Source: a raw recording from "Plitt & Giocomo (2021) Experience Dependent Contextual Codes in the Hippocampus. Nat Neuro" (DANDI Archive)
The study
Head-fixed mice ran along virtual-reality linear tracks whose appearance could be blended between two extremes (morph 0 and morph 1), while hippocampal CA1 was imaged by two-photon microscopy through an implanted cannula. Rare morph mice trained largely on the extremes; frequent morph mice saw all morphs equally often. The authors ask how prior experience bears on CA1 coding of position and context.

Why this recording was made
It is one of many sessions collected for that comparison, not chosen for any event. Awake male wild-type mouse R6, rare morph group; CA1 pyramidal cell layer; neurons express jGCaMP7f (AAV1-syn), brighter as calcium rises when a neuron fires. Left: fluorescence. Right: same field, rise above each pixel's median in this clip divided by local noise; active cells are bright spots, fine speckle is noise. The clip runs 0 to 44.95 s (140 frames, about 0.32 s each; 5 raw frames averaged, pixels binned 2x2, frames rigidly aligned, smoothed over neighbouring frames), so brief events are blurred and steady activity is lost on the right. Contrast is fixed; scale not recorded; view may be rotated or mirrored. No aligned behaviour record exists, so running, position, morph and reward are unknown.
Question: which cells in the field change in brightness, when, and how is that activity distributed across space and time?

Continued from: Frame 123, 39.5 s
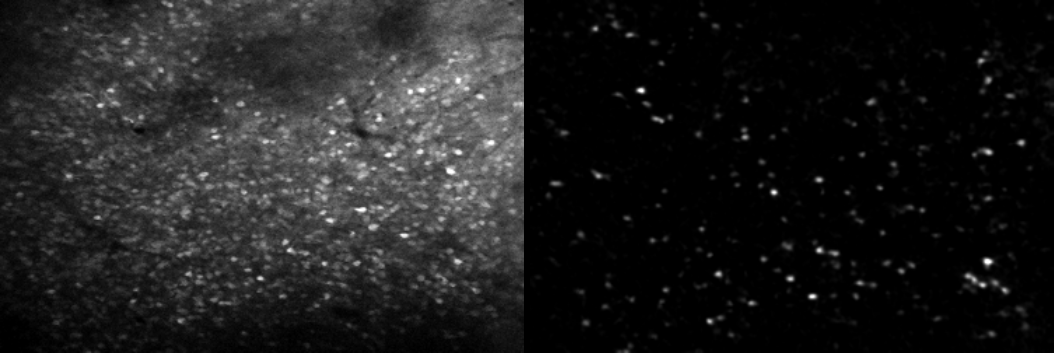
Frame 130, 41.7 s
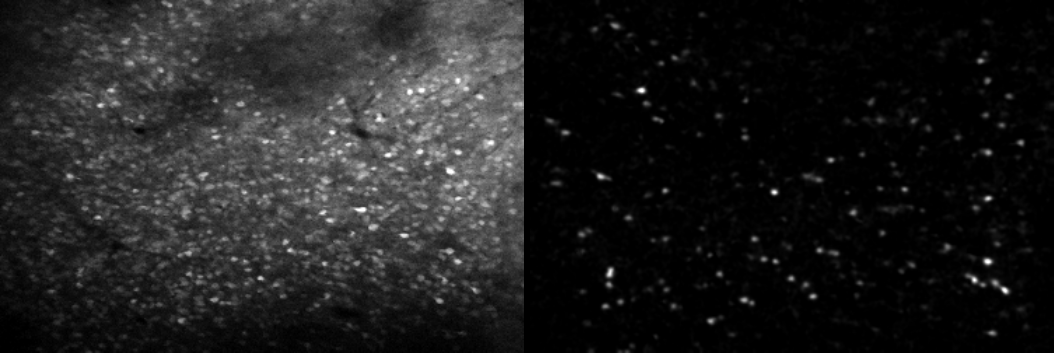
Firing picks up on the left side of the sheet while several lower-centre neurons clear their calcium. At the lower left of the close-up, an elongated source, barely detectable at 39.5 s, emerges by 40.1 s and climbs through 41.7 s. The rounder soma beneath it, already dim, strengthens over the same period but levels off by about 41 s. The shared onset could reflect common input, but their divergence suggests separate neurons; the elongated source may itself be two touching somata or a soma with a process. Its two-second climb suggests repeated spiking.

Higher up, a small soma rises from 40.1 s, peaks near 41 s and begins to fade, a shorter bout. A source with a tail at the left edge of the close-up dips until 40.1 s, then rebrightens, probably a renewed bout of firing.

In the far lower-right row, the rightmost cell and one within the row strengthen until about 40.4 s and then hold or ease slightly, while the soma that fired first keeps dimming, so the row's members still follow separate courses. The upper-left neuron stays strong, and a bright soma right of the close-up's centre holds. Faint streaks in the right half lack soma shape and could be slight tissue movement.

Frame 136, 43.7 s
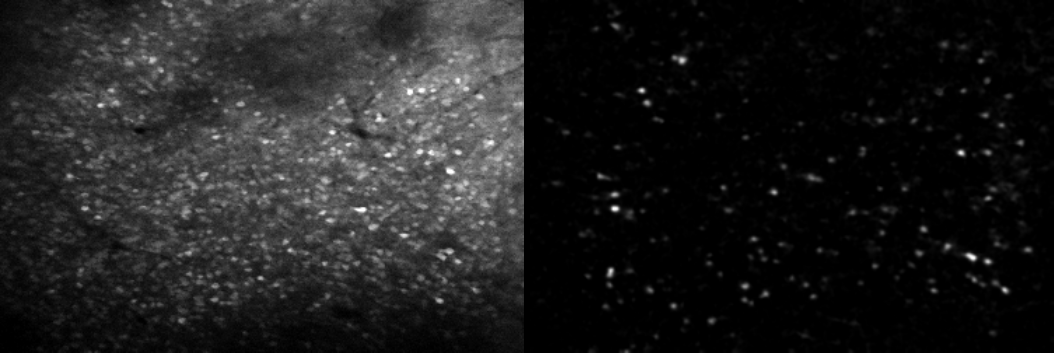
Activity in the lower-right cluster passes from its earlier leaders to neurons just above the row, while a new set switches on along the left. Between two cells that were already active, an elongated source emerges at about 42.0 s and climbs through 43.7 s. The strong soma to its right dims steadily over the same period, as does most of the row below. The slow climb suggests repeated spiking, while calcium clearance now probably exceeds entry in the fading cells. This handover between close neighbours weakens the case that one shared drive sustains the whole cluster.

Higher in the close-up, a soma appears by 42.7 s and is strong by 43.7 s, beside a neighbour that dims slightly.

On the left, one neuron strengthens from about 42 s, and a cell just above it follows about a second later as the tailed source nearby fades. In the upper left, activity passes between two touching cells: the smaller peaks near 42.4 s and fades, while the larger climbs throughout and outshines it by about 43 s, so these are probably separate neurons. Below them, a long-active neuron declines and its own neighbour strengthens. These overlapping onsets, far apart, still show no front.

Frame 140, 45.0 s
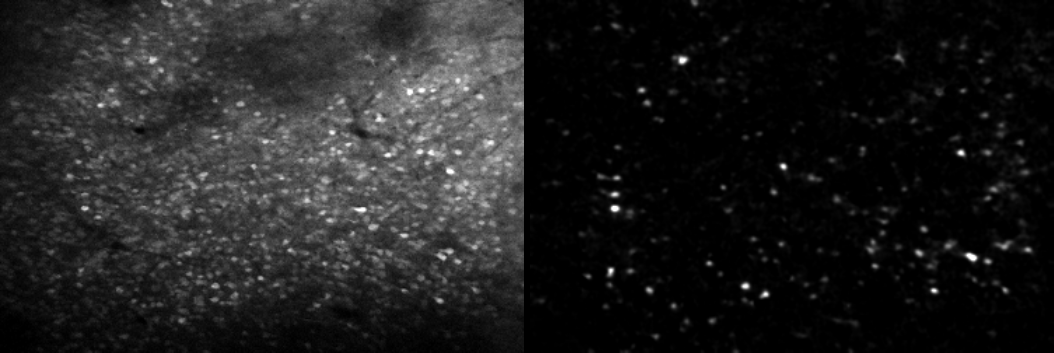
As the clip ends, neurons that fired together about 28 s earlier are active again. Cells in the lower right, left side and upper left that were strong near 17 s are strong once more, after being quiet in between, and they have come back in nearly the same order: row cells first at about 39 to 40 s, as at about 13 s, then lower-left, left-side, upper-left and finally central lower-right cells. A repeated sequence of firing across scattered neurons would fit the mouse passing again through similar positions, though its position is unknown and a recurring internal state could do the same.

The elongated lower-right source recruited near 42 s strengthens and then holds, so it probably keeps firing, while the row beneath it clears calcium. A soma to its left and another low in the close-up brighten until about 44.5 s and then hold. Irregular patches on both sides of the group also rise, but they could be overlapping cells or processes.

Far away, a mid-field neuron, faint at 43.7 s, is strong by 44.6 s, and two lower-centre somata strengthen. Of the touching upper-left cells, the larger brightens further while the smaller fades. A star-shaped source near the vessel appears from about 44.6 s; it could be a neuron with processes or slight tissue movement. No front of activity crosses the sheet, so the order lies in which cells fire, not where they sit; place or context tuning cannot be tested here.

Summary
CA1 neurons signal with bouts of spikes. Each bout admits calcium, brightening jGCaMP7f, and the signal fades as calcium is cleared. Over 45 s a sparse minority was active at any moment, roughly 8 to 20% of about 440 candidate cells, and membership kept changing. A loose lower-middle group led at 0 s and mostly dimmed by 3.9 s. The active set then changed gradually until about 12 s and much faster from about 13 to 22 s. Lower-right neurons became prominent from about 13 s and handed activity between neighbours until past 20 s, while the rest of the sheet was at its quietest near 19 s. Activity then widened to central, left-edge and lower neurons, and the number of strongly active cells peaked near 26 s. It moved to the lower centre and upper middle (27 to 32 s), then to the lower right and upper left (34 to 45 s). Strong cells typically took one to three seconds to climb, probably during spike trains.

From about 39 s, scattered neurons that had fired between 13 and 18 s fired again, in nearly the same order and about 26 to 28 s later. Distant cells are therefore recruited in a repeatable sequence, without a visible travelling front.

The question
The movie answers most of this. It shows which somata brighten and when, although candidate cells were counted from bright spots, so touching neurons may be merged and steadily active cells are missed. Active cells are scattered across the sheet throughout, with loose clusters, especially in the lower right at 17 to 22 s and near 40 s. Onset time does not change systematically with position, and near neighbours often change in opposite directions; activity is only weakly more similar between cells about one soma apart. In time, the population does not return to an earlier pattern except once: 13 to 18 s recurs at 39 to 45 s. Without behaviour, position, context and the effect of experience cannot be tested.

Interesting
1. A distributed sequence returns. The population at 17.1 and 45.0 s correlates at 0.56, against at most 0.10 when each cell's trace is shifted at random, and the match holds outside the lower-right cluster and in raw fluorescence. Among 22 cells active in both episodes and quiet between, onset order is strongly preserved (rank correlation 0.83). A second pass along the track is the likely cause: in two other recordings of this mouse, population patterns recurred around the start of successive laps. A partial match would also fit, since place cells in another study of head-fixed mice were active in only about 72% of laps (PMC7906988). I am confident of the recurrence but only moderately of its cause. Compare with position on more laps, and ask whether the second pass had the same morph.

2. Many neurons climb for one to three seconds, such as the elongated source at 40 to 42 s. Prolonged firing, perhaps within a place field, is likely; temporal smoothing contributes less than a second. Confidence is moderate. Deconvolve unaveraged data, or record spikes simultaneously.

3. Lower-right neighbours exchange activity within a cluster at 13 to 20 s and 39 to 45 s. Several cells are the same in both, so these are not two independent examples of clustering. Partly shared input is possible, but chance or mixed signals could explain it, and a large study of freely moving mice found no clustering of place cells in CA1 (PMC12933062). Confidence is low. Compare correlation with distance across sessions after neuropil correction.

4. A weak, field-wide rise near 16.5 s lifts raw fluorescence between active cells by about 7%. In two other recordings of this mouse, the background tended to rise with running speed, so this may mark running, through neuropil calcium or slight focus movement. Confidence is low. Align it with the treadmill record and a structural channel.

